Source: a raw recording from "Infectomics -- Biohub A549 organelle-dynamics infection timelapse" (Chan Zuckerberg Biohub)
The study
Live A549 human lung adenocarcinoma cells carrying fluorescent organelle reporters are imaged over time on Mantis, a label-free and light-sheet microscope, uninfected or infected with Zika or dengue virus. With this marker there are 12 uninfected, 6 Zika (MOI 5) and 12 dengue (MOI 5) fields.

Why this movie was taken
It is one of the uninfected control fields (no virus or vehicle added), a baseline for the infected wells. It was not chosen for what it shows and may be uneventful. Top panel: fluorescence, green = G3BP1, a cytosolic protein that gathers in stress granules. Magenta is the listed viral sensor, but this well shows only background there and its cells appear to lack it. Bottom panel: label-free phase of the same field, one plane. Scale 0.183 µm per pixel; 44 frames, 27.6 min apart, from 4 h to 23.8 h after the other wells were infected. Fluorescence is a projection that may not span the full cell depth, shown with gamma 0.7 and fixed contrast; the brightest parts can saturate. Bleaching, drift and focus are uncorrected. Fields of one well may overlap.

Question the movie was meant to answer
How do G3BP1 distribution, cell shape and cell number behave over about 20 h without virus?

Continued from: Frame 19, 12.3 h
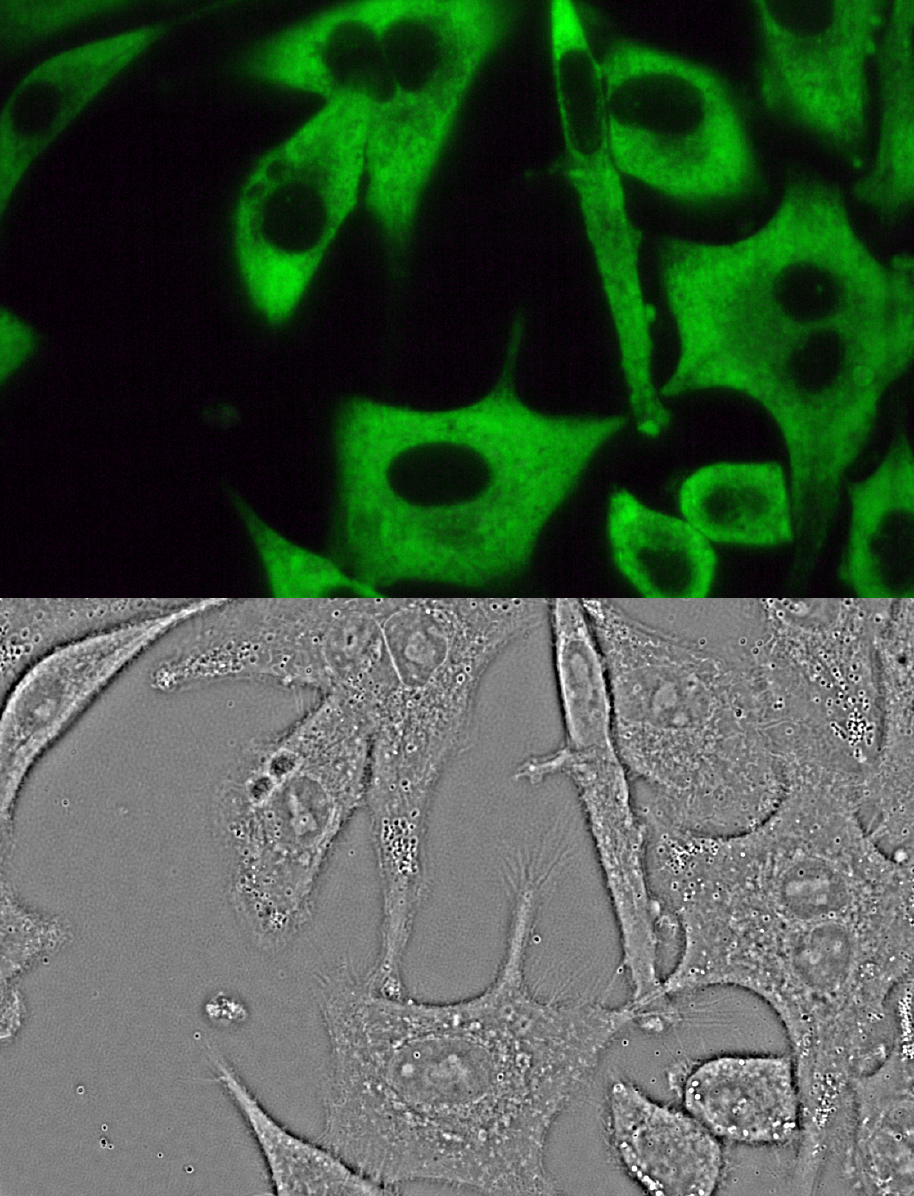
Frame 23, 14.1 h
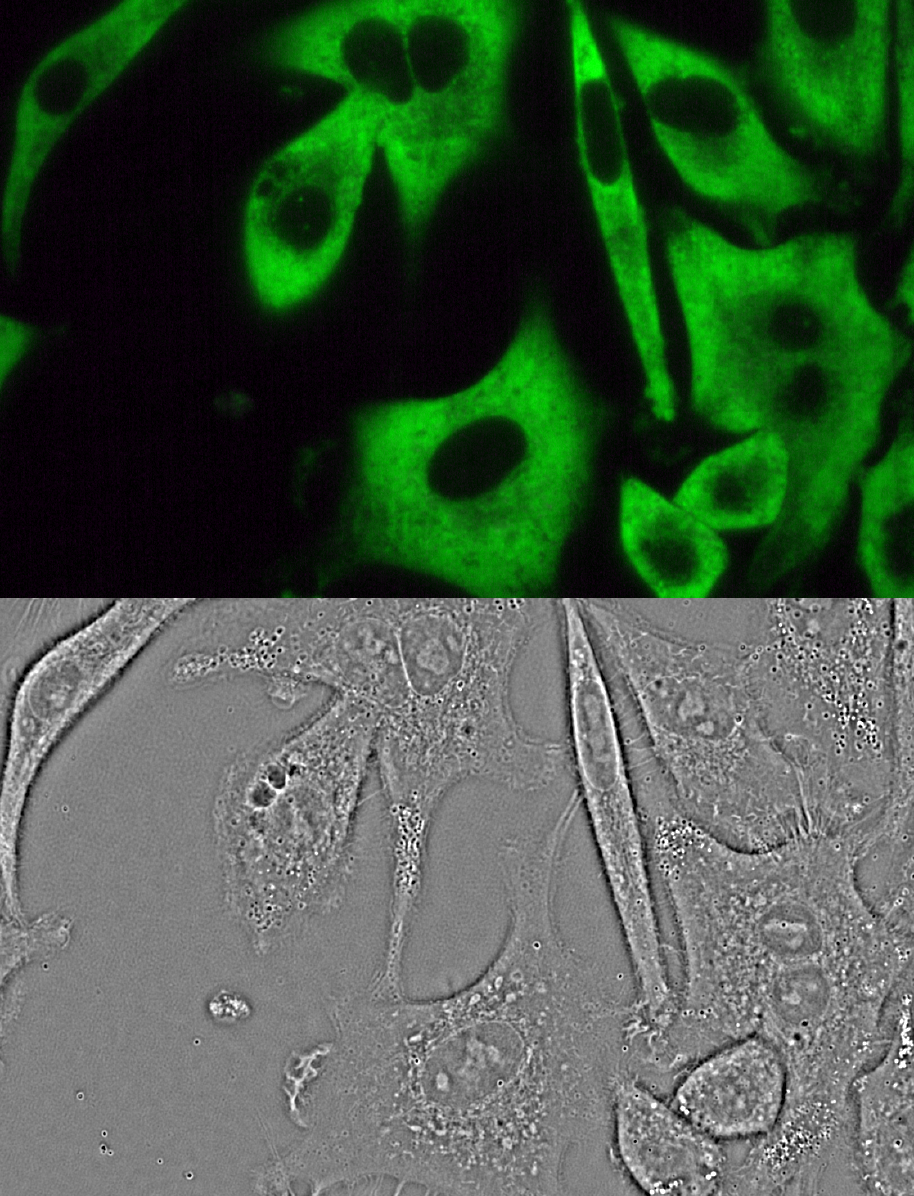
The central cell reverses again and rebuilds the front it seemed to have abandoned, so the 12.3 h downward shift was not a lasting polarity. Its side process withdraws by 13.7 h, while the thin upper stalk fills out from 13.2 h into a broad, G3BP1-containing wedge, probably growing along its old retraction fibres. The nucleus tilts toward that wedge by 14.1 h, following the reopened front rather than leading it.

Contact probably shapes other moves. At 13.7 h a new lamella from the 7.2 h sisters, ruffled at its tip, reaches the protrusion that crosses the slender cell and probably belongs to the oval neighbour. By 14.1 h that protrusion is gone, and fine fibres span a new gap between the slender cell and the oval neighbour, as if that neighbour had pulled it back. This fits contact inhibition between the oval cell and the sisters, though timing alone cannot prove it. With the crossing gone, the slender cell is a smooth spindle, its nucleus shifted toward the lower tip.

The elongated lower cell leaves by 13.7 h, lowering the count by migration. The binucleate cell spreads into the gap beside the compact pair. G3BP1 stays diffuse, and no cell divides.

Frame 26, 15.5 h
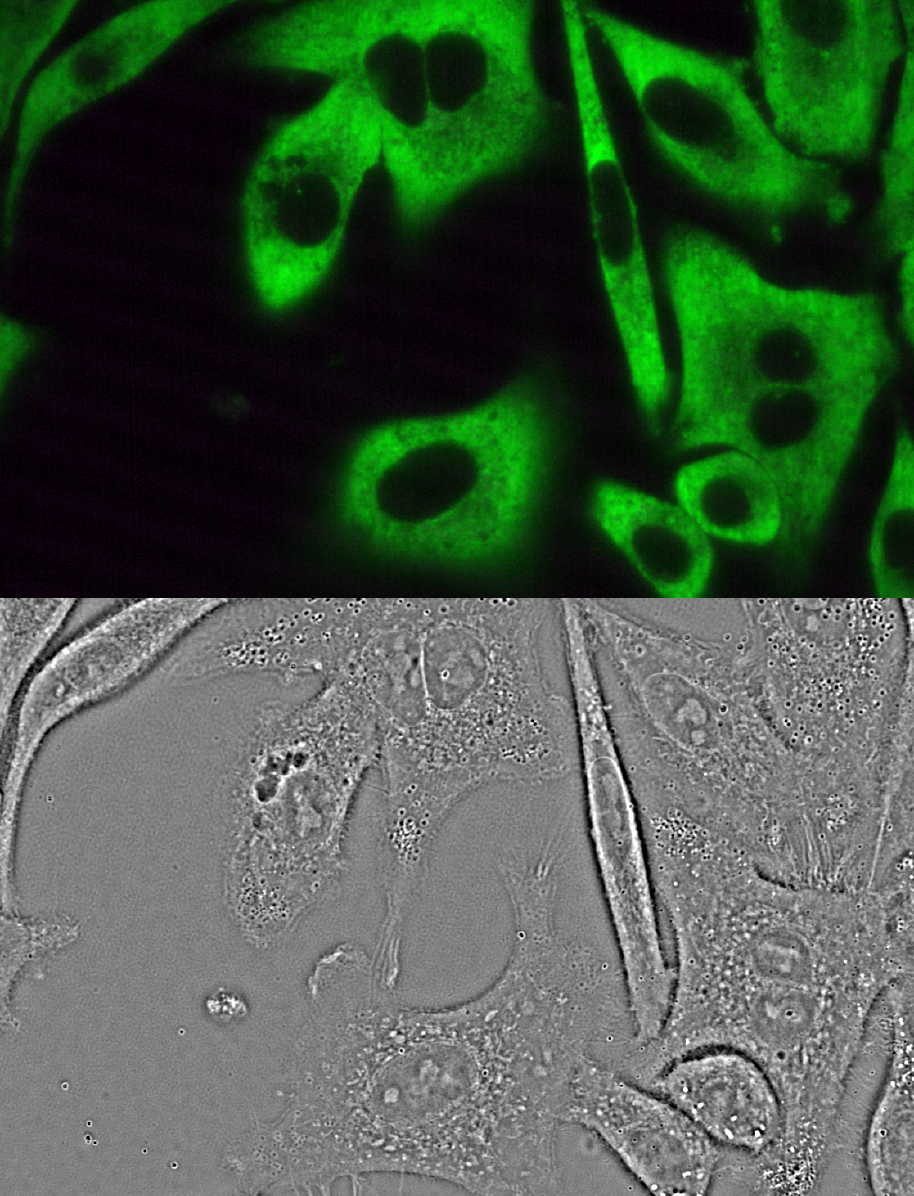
The central cell again loses its upper front, so the wedge rebuilt by 14.1 h was another temporary protrusion. The wedge narrows to a thin arm ending in probable retraction fibres, and its nucleus moves toward the opposite side. Phase still shows a broad lamella, so its smaller, rounder G3BP1 outline partly reflects fluorescence sampled at a different depth.

The sister's arm thins as its droplet-like granules withdraw toward the cell body from 14.6 h, and its tip frays next to the central cell, suggesting that their contact is weakening. The slender cell loses the ruffles at its lower tip. Its nucleus then slides toward that tip from 14.6 h, by roughly 6–7 µm in each of the next two intervals, probably pulled or pushed by actomyosin.

The lone cell's vacuoles multiply and regroup after a ruffle appears beside it at 14.6 h; macropinocytosis and vacuole fusion are possible. One cell of the compact pair rounds up but keeps its nucleus, while its partner reaches the central cell's margin. Another cell enters at the upper left. G3BP1 stays diffuse, and no cell divides.

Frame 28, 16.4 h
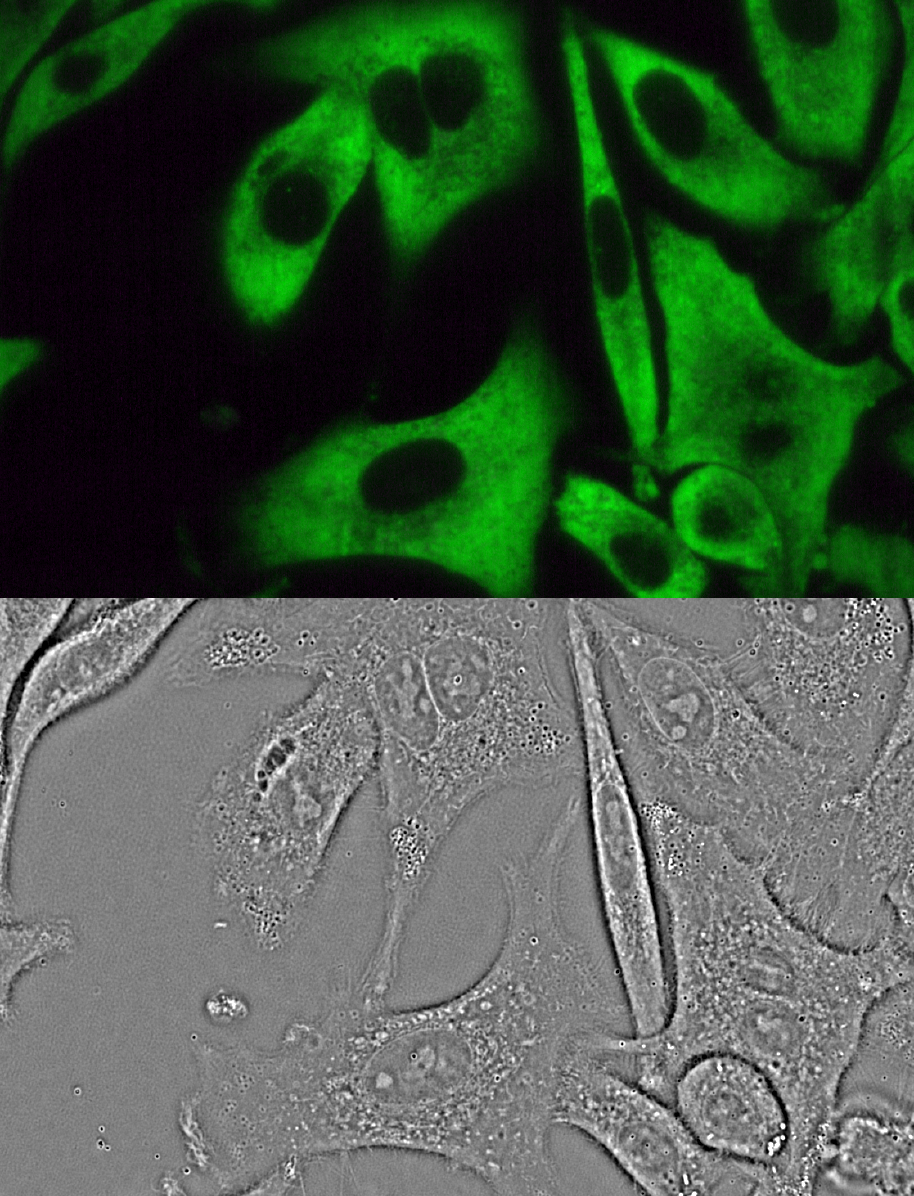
The central cell commits to a broader front, at least for now, and spreads on the side facing the open substrate. Phase shows its ruffled margin advancing that way, and its nucleus stays roughly aligned with the new long axis. Actin assembly there probably outpaces retraction, although its wider G3BP1 outline partly reflects a changed sampling depth. The sister's thin arm still meets its upper edge, so the contact I thought was weakening has held or re-formed.

A cell at the lower right edge rounds up by 16.0 h with G3BP1 throughout and no clear nucleus, then becomes irregular and bleb-edged by 16.4 h. This fits mitosis, but the cell is cut off and no daughters are resolved.

The binucleate cell draws its upper edge into a concave arc as its corner arm lengthens. Its nuclei look filled with G3BP1, but phase still shows both, so this is a depth effect. The slender cell's tip ruffles near the compact pair. The lone cell's vacuoles consolidate. No clear stress granules appear.

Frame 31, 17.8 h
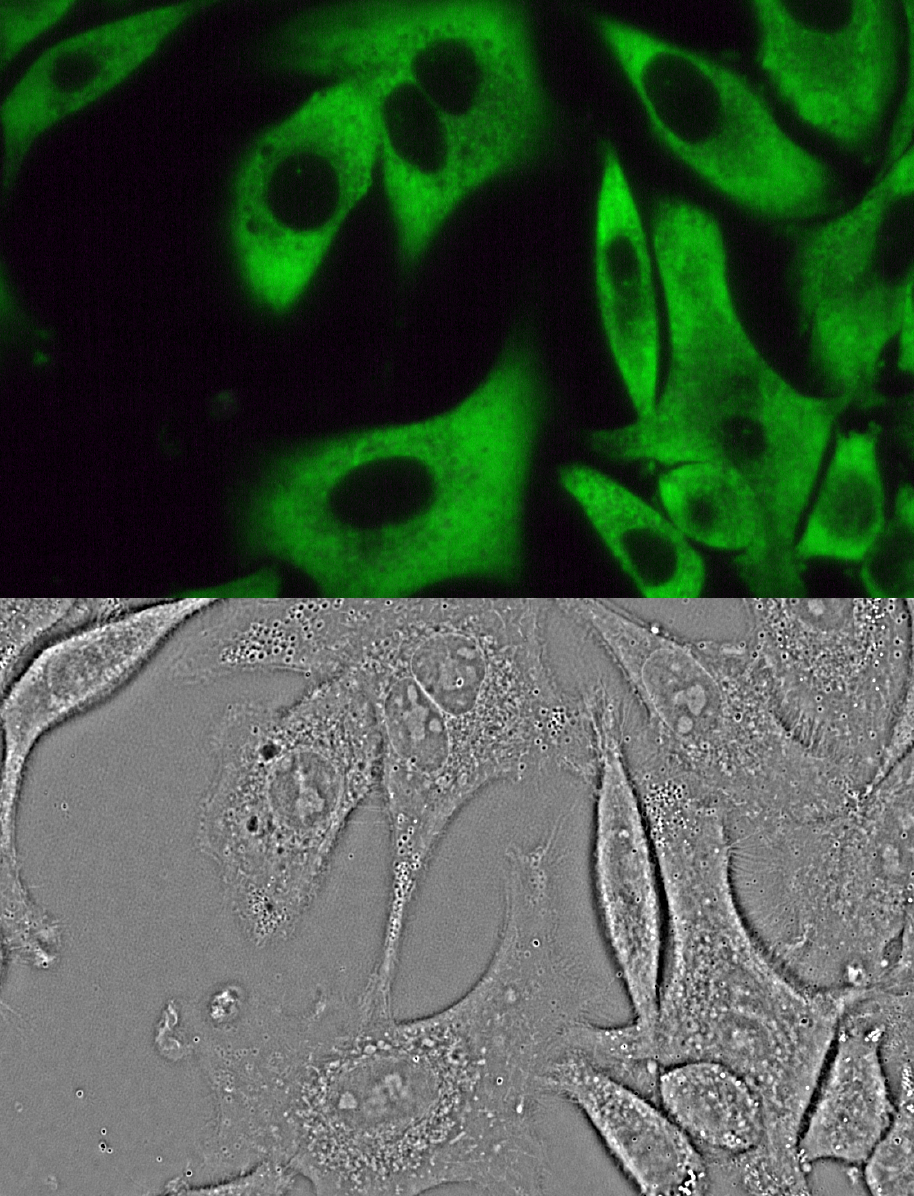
The slender cell releases its long upper tail. The tail is still taut at 16.9 h, but by 17.4 h the body has recoiled to a blunt end with thin retraction fibres, and its nucleus is pinched. Such a snap fits adhesions failing under actomyosin tension. By 17.8 h the end is pointed again, with fine projections, so it regrows rather than simply following the lower tip, whose ruffle has shrunk.

The cell at the lower right edge regains a G3BP1-free nucleus by 16.9 h, still studded with blebs, and respreads into an angular shape. A second cell with its own G3BP1-poor nucleus already touches it at 16.9 h, one interval after the blebbed stage. Two small cells where one had rounded up strengthen the mitosis reading, although the split itself was not caught.

The binucleate cell rounds its pointed upper corner into a broad lobe as its right-hand arm shortens. The lone cell's vacuole cluster disperses into separate compartments, so the earlier consolidation was temporary. One sister's droplet-like granules move back along its arm toward the central cell. G3BP1 stays diffuse through the recoil, with no clear stress granules.

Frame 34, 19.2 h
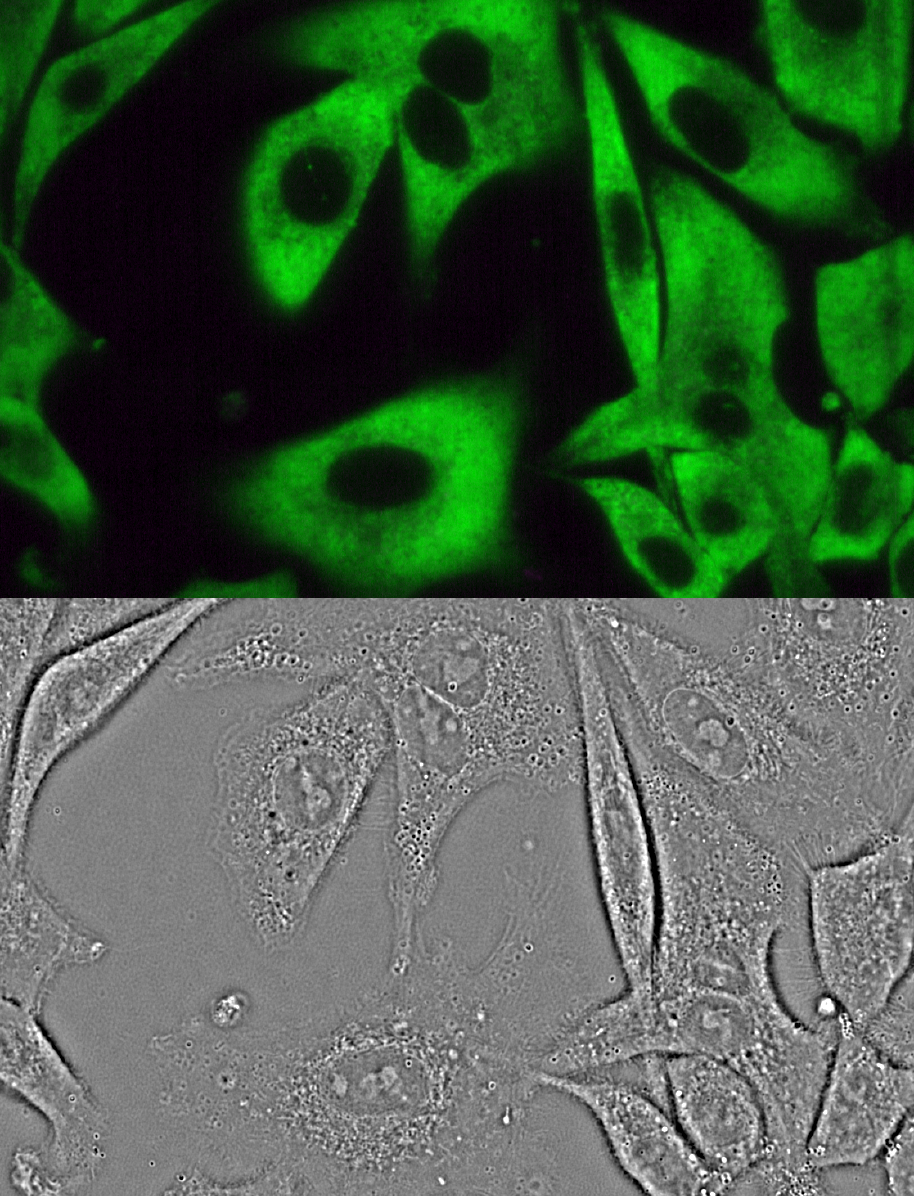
The slender cell rebuilds the upper end it lost at 17.4 h. Its blunt tip climbs steadily, reaches the top edge by about 18.7 h and keeps its lower contact, so the recoil reset adhesions without fixing a new direction. Regrowth over about an hour, against a snap within one interval, fits actin-driven extension being slower than release of stored tension.

The central cell withdraws its upper arm from 18.3 h, leaving probable retraction fibres. The sister's arm tip ruffles where it had met that cell, then shortens, so this contact finally seems to be loosening. The binucleate cell broadens its upper lobe and sends a pointed arm past the compact pair.

The large cell at the right edge contracts to a compact, angular body by 19.2 h with its nucleus indistinct; early mitotic rounding is possible, but so is simple retraction. A small G3BP1-containing body beside it may be a shed fragment.

The lone cell's vacuoles mostly disappear. Two cells enter at the left edge, raising the count by migration. G3BP1 shows no clear stress granules.

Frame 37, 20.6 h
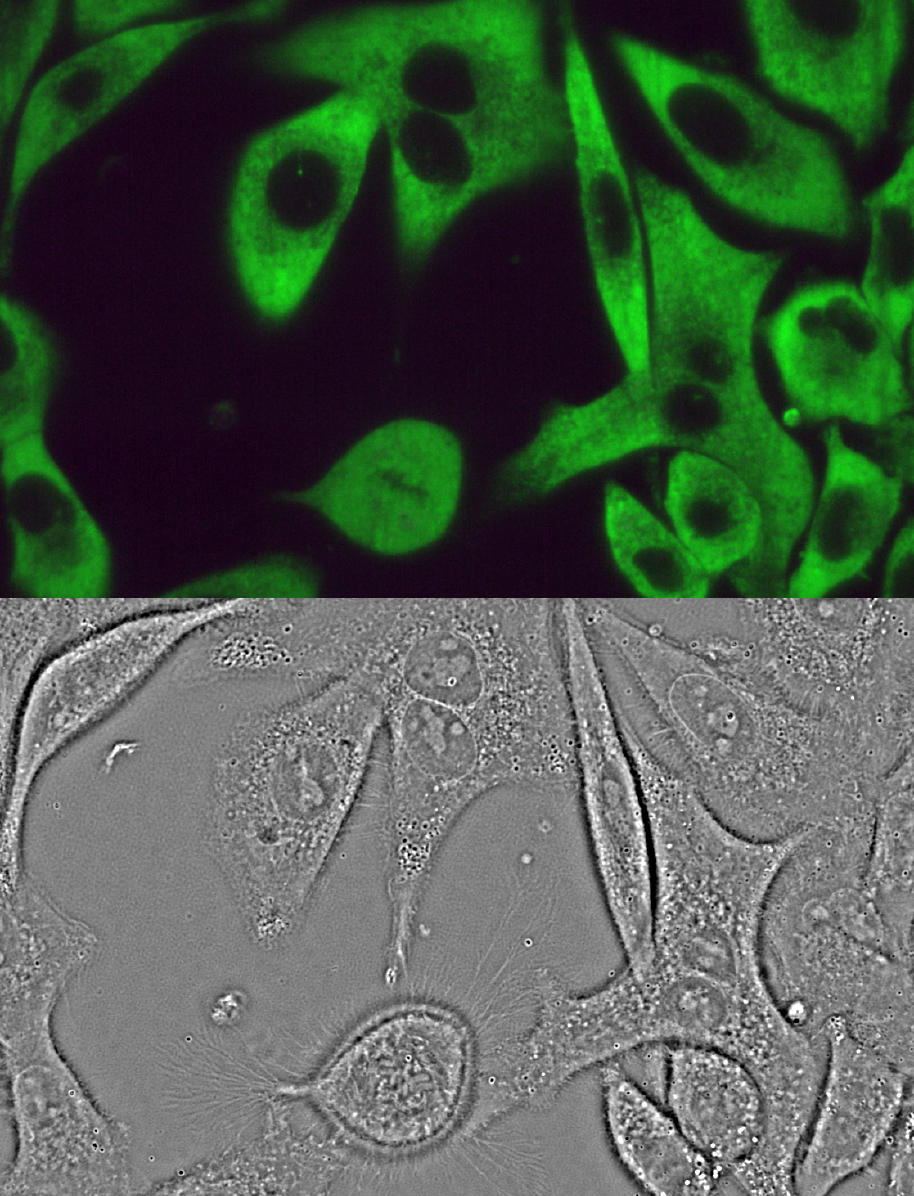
The central cell enters mitosis. At 20.1 h it has narrowed its upper edge but keeps a G3BP1-free nucleus. By 20.6 h it has rounded up, G3BP1 fills the former nuclear space, and a dark bar about 11 µm long and 3 µm wide probably marks the chromosome plate, so envelope breakdown and chromosome gathering fit within one 28-minute interval. Radiating retraction fibres keep its old footprint. The plate lies oblique to the former long axis, about 40° from the line of the interphase nucleus, so the spindle is neither along nor straight across that axis. Rounding also breaks the contact with the sister's arm, visible until about 20.1 h.

The right-edge cell probably divides, supporting mitotic rounding at 19.2 h. It is strongly blebbed at 19.7 h, as cells often are at mitotic exit, and by 20.1 h it is smaller with a re-formed nucleus and a likely daughter beside it. That nucleus is already indented at 20.1 h and clearly lobed by 20.6 h, perhaps from uneven reassembly or chromosome missegregation.

The binucleate cell widens its arm toward the vacated space. G3BP1 forms no clear stress granules, even in mitosis.

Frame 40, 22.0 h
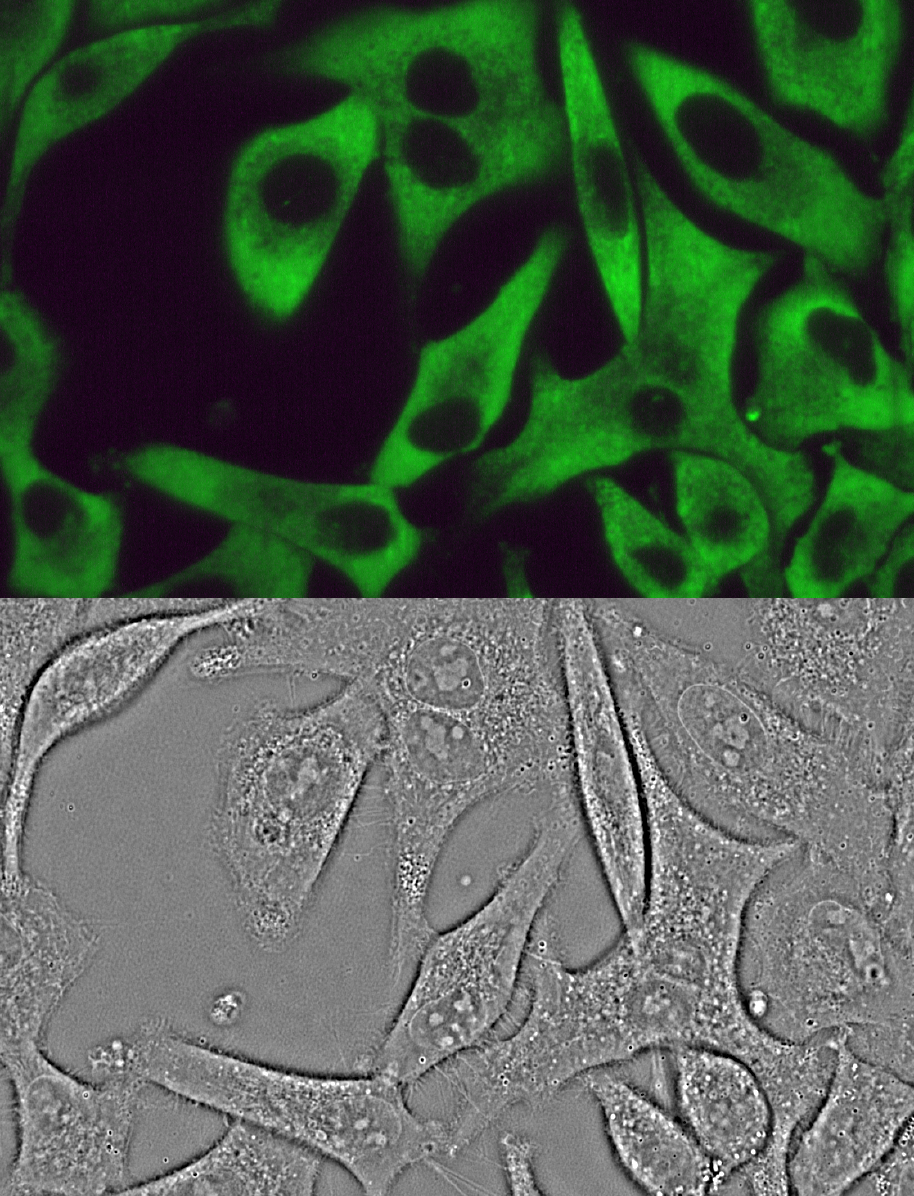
The central cell completes division, adding a second clearly seen home-grown division to the count. Within one interval, by 21.0 h, the metaphase cell becomes two daughters, each with a G3BP1-free bar on the side facing its sister. Those bars are probably still-compact chromosomes in re-forming nuclei, since condensed chromatin excludes G3BP1 with or without an envelope. They lie within about 10° of the 20.6 h plate, so the spindle did not visibly turn. The daughters nevertheless sit obliquely to each other, probably because they slid or crawled after chromosome separation.

The daughters then respread in opposite directions along the mother's retraction fibres, one reaching up between the 7.2 h sister's arm and the slender cell, the other toward the left-edge cells. That sister's arm meets the upper daughter by 21.0 h. Nuclei enlarge and show nucleoli by 22.0 h, probably as import and rRNA transcription resume. The daughters still meet at a narrow point, so abscission may be incomplete.

The right-edge daughter flattens, and its nucleus enlarges but keeps two lobes joined at a waist at 22.0 h, so uneven reassembly and missegregation both remain possible. G3BP1 stays diffuse, without clear stress granules.

